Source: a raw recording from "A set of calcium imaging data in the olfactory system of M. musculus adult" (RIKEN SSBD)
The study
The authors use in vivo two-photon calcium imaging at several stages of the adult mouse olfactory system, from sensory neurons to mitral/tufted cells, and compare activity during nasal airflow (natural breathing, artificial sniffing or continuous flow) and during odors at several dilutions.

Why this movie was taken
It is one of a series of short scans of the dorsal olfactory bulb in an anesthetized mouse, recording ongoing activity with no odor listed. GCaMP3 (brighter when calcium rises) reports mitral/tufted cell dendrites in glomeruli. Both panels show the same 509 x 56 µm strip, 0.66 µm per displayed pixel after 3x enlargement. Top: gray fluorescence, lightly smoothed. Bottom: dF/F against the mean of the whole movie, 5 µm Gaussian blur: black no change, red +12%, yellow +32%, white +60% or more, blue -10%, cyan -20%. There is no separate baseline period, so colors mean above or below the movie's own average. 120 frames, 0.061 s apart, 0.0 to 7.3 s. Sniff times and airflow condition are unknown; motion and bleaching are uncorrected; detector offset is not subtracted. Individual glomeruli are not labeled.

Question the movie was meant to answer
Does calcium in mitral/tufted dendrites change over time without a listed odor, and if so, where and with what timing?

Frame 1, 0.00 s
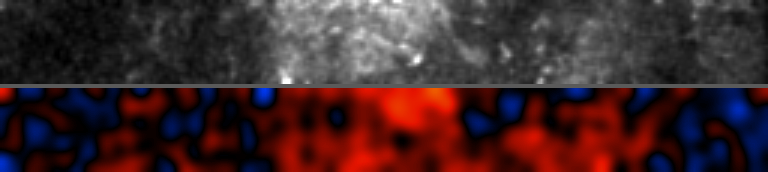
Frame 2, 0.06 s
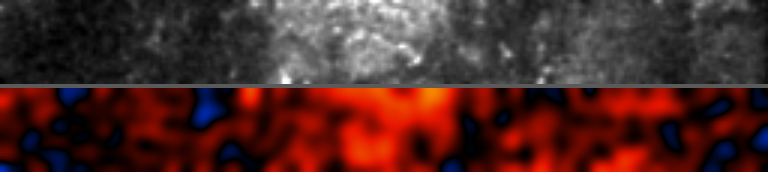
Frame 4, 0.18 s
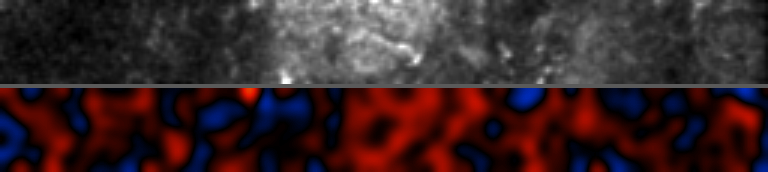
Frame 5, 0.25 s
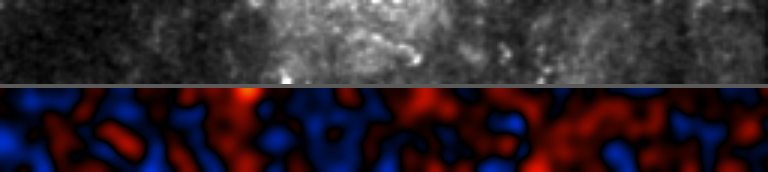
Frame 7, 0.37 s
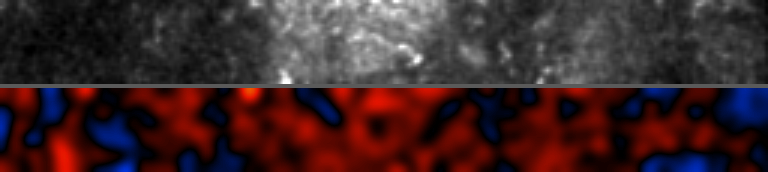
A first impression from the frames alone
Adjacent glomerular regions run on different clocks: one pulses every 0.37 s, the other switches over seconds. Seen: the central tufts give 20 pulses about 0.37 s apart with swings of 6 to 9%. The patch, about 100 µm or so away, stays high at about 0.9 to 2.0 s and 4.0 to 4.75 s, is mostly low between, and shows no steady 0.37 s striping in the kymograph. The two take opposite signs at 1.04, 2.27, 4.36 and 7.30 s, so bleaching or one shared focus shift is a poor explanation. Known from other work: many glomeruli lock to breathing under anesthesia. Inference: the patch's mitral and tufted cells receive weak airflow drive or are held down by inhibition, so ongoing bulb output may contain rhythm-locked and slow-switching channels side by side.

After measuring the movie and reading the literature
Neighboring smell-map patches follow different tempos without odor
With no odor listed, one patch of output-neuron dendrites in an anesthetized mouse's smell center pulsed about 2.7 times a second, probably with breathing, while a patch about 160 µm away showed no clear trace of that beat and rose and fell over seconds.

First, what could not be tested: there is no sniff trace, no repeat scan of this field, no label for single glomeruli and no measure of axial motion. Breathing as the cause, and every mechanism for the slow patch, are therefore inferences.

What is seen is firm. The central tuft gave 20 pulses 0.371 s apart, swinging about 11%, with 83% of its power near 2.7 Hz. A dimmer patch about 160 µm away had 1% of its power there and 83% below 1.2 Hz, and was high in four spells. Halves of each patch agreed (0.87, 0.88), and both display panels gave the same traces.

The patch does not hide a similar rhythm: its 2.7 Hz amplitude was 0.69%, below local background, while added 2-3% rhythms were recovered. One high-pass test came out marginally above background (0.62% against 0.58%), so a beat of about 1% remains possible.

Equal tiles replaced hand-drawn boxes. Seven of 12 beat, all left of x 448, and 3 of 12 were slow, all to the right. Two facts narrow the original claim. The beat also occupies dim tissue left of the tuft, and the slow domain runs to the strip's right edge, so neither is shown to be a single glomerulus. Signs differed 46% of the time, so the regions are independent rather than opposed. With about three rises, 'clock' is too strong.

Movie 26 repeats the contrast, with one clearly slow, non-rhythmic tile of 12 beside rhythmic ones. Movie 15 does not, with none of 12 slow. Against a strict division, 3 tiles of movie 26 were both slow and rhythmic.

Could processing create this? Averaging space within a patch and dividing by the movie mean can rescale a signal but cannot make one region beat and another not; sampling at 16 Hz resolves 2.7 Hz. A seven-second excerpt does limit the slow rhythm. In-plane motion is small and a fit favours gain change, but small shifts accompany the beat and axial motion could mimic gain.

The likeliest reading is unequal breathing drive among neighbouring glomeruli, with spontaneous bursts where it is weak. The nearest paper opened, PMC7378796, already reports that most but not all bulb units lock to sniffs. PMC8059884 reports spontaneous glomerular transients, PMC13116878 unequal resting glomeruli, and PMC3166066 units that do not follow respiration. What is left is a side-by-side example. The probable source paper, Iwata and colleagues 2017, was not readable and may contain it.

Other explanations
1. Tissue motion or focus change with breathing (about 7%): shifts at the beat are under 0.1 px, and a fit assigns the centre 6.8% gain modulation; tissue right of x 450 hardly beats. Against my dismissal: small shifts do accompany the beat, dim tissue to the left beats too, and axial motion, which can look like gain, was not measured.
2. Blood flow, bleaching or laser drift makes the slow change (about 5%): bleaching cannot rise repeatedly; a laser change would be shared, but slow centre-patch r is 0.13; 10% in one frame is fast for blood volume.
3. Slow activity is a wider bulb or anesthesia state (about 13%): slow signals correlate 0.6-0.78 between the patch and tissue to its right, and 3 of 12 adjacent tiles share high slow variance. But it is not shared with the centre, and the centre's pulses do not grow when the patch is high (4.75% against 5.41%).
4. The patch is rhythmic but masked: excluded at the centre's size, not below about 1-1.5%.
5. Inhibition of the patch by the pulsing region: no evidence; signs differ 46% of the time. Not tested by perturbation.

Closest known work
NEAREST: PMC7378796 (opened, passages): most sensory-axon glomeruli lock to sniffs in anesthetized mice (90.2% or 100% by two tests), as do many tufted and few mitral cells. Same: respiratory locking at baseline with some unlocked units. Left as new: a side-by-side M/T example of a rhythmic patch and a slow, unlocked one.
PMC8059884 (opened, passages): Fig. 6F caption describes spontaneous transients without odor in one glomerulus, matched between glutamate input and M/T calcium. Differs: no contrast with a breathing-locked neighbour in the passages read.
PMC13116878 (opened, passages): glomerulus-specific basal activity in awake mice, with ongoing fluctuations and dependence on airflow, cholinergic input and anesthesia. Differs: mean levels, not rhythms.
PMC3166066 (opened, passages): in rat, 67% of units synchronise to respiration, others do not, and a few oscillate over minutes. Differs: single units, far slower rhythm.
PMC3432043 (opened, passages): in rat M/T cells, 36.1% had respiration-synchronised discharge before odor. Differs: single cells.
PMC6597857 (opened, passages): clean-air inhalation responses in 9.5% of superficial tufted cells and none of 89 mitral cells.
PMC3610170 (opened, passages): sniff-locked M/T fluorescence in anesthetized mice.

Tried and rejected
In-plane motion as the source: shifts too small, gain dominates. Defocus for the slow patch: no sharpness link. Slow state shared by patch and centre: r 0.13, p 0.5. Slow patch gating the centre's pulse size: slightly smaller when high, not convincing. Patch rises at one phase of the pulse: three clear rises at -0.16, -1.73 and 0.21 rad, too few to test. Offset hiding the patch rhythm: no. My own first claim that the beat is confined to patches: rejected, since the dim left tissue beats. Strict two-class split of regions: rejected, 3 of 36 tiles are mixed. The lag of about 40 ms between two rhythmic patches of movie 26 was not pursued. Not possible here: sniff-triggered averaging, sensory-axon imaging, axial-motion measurement, repeat scans.

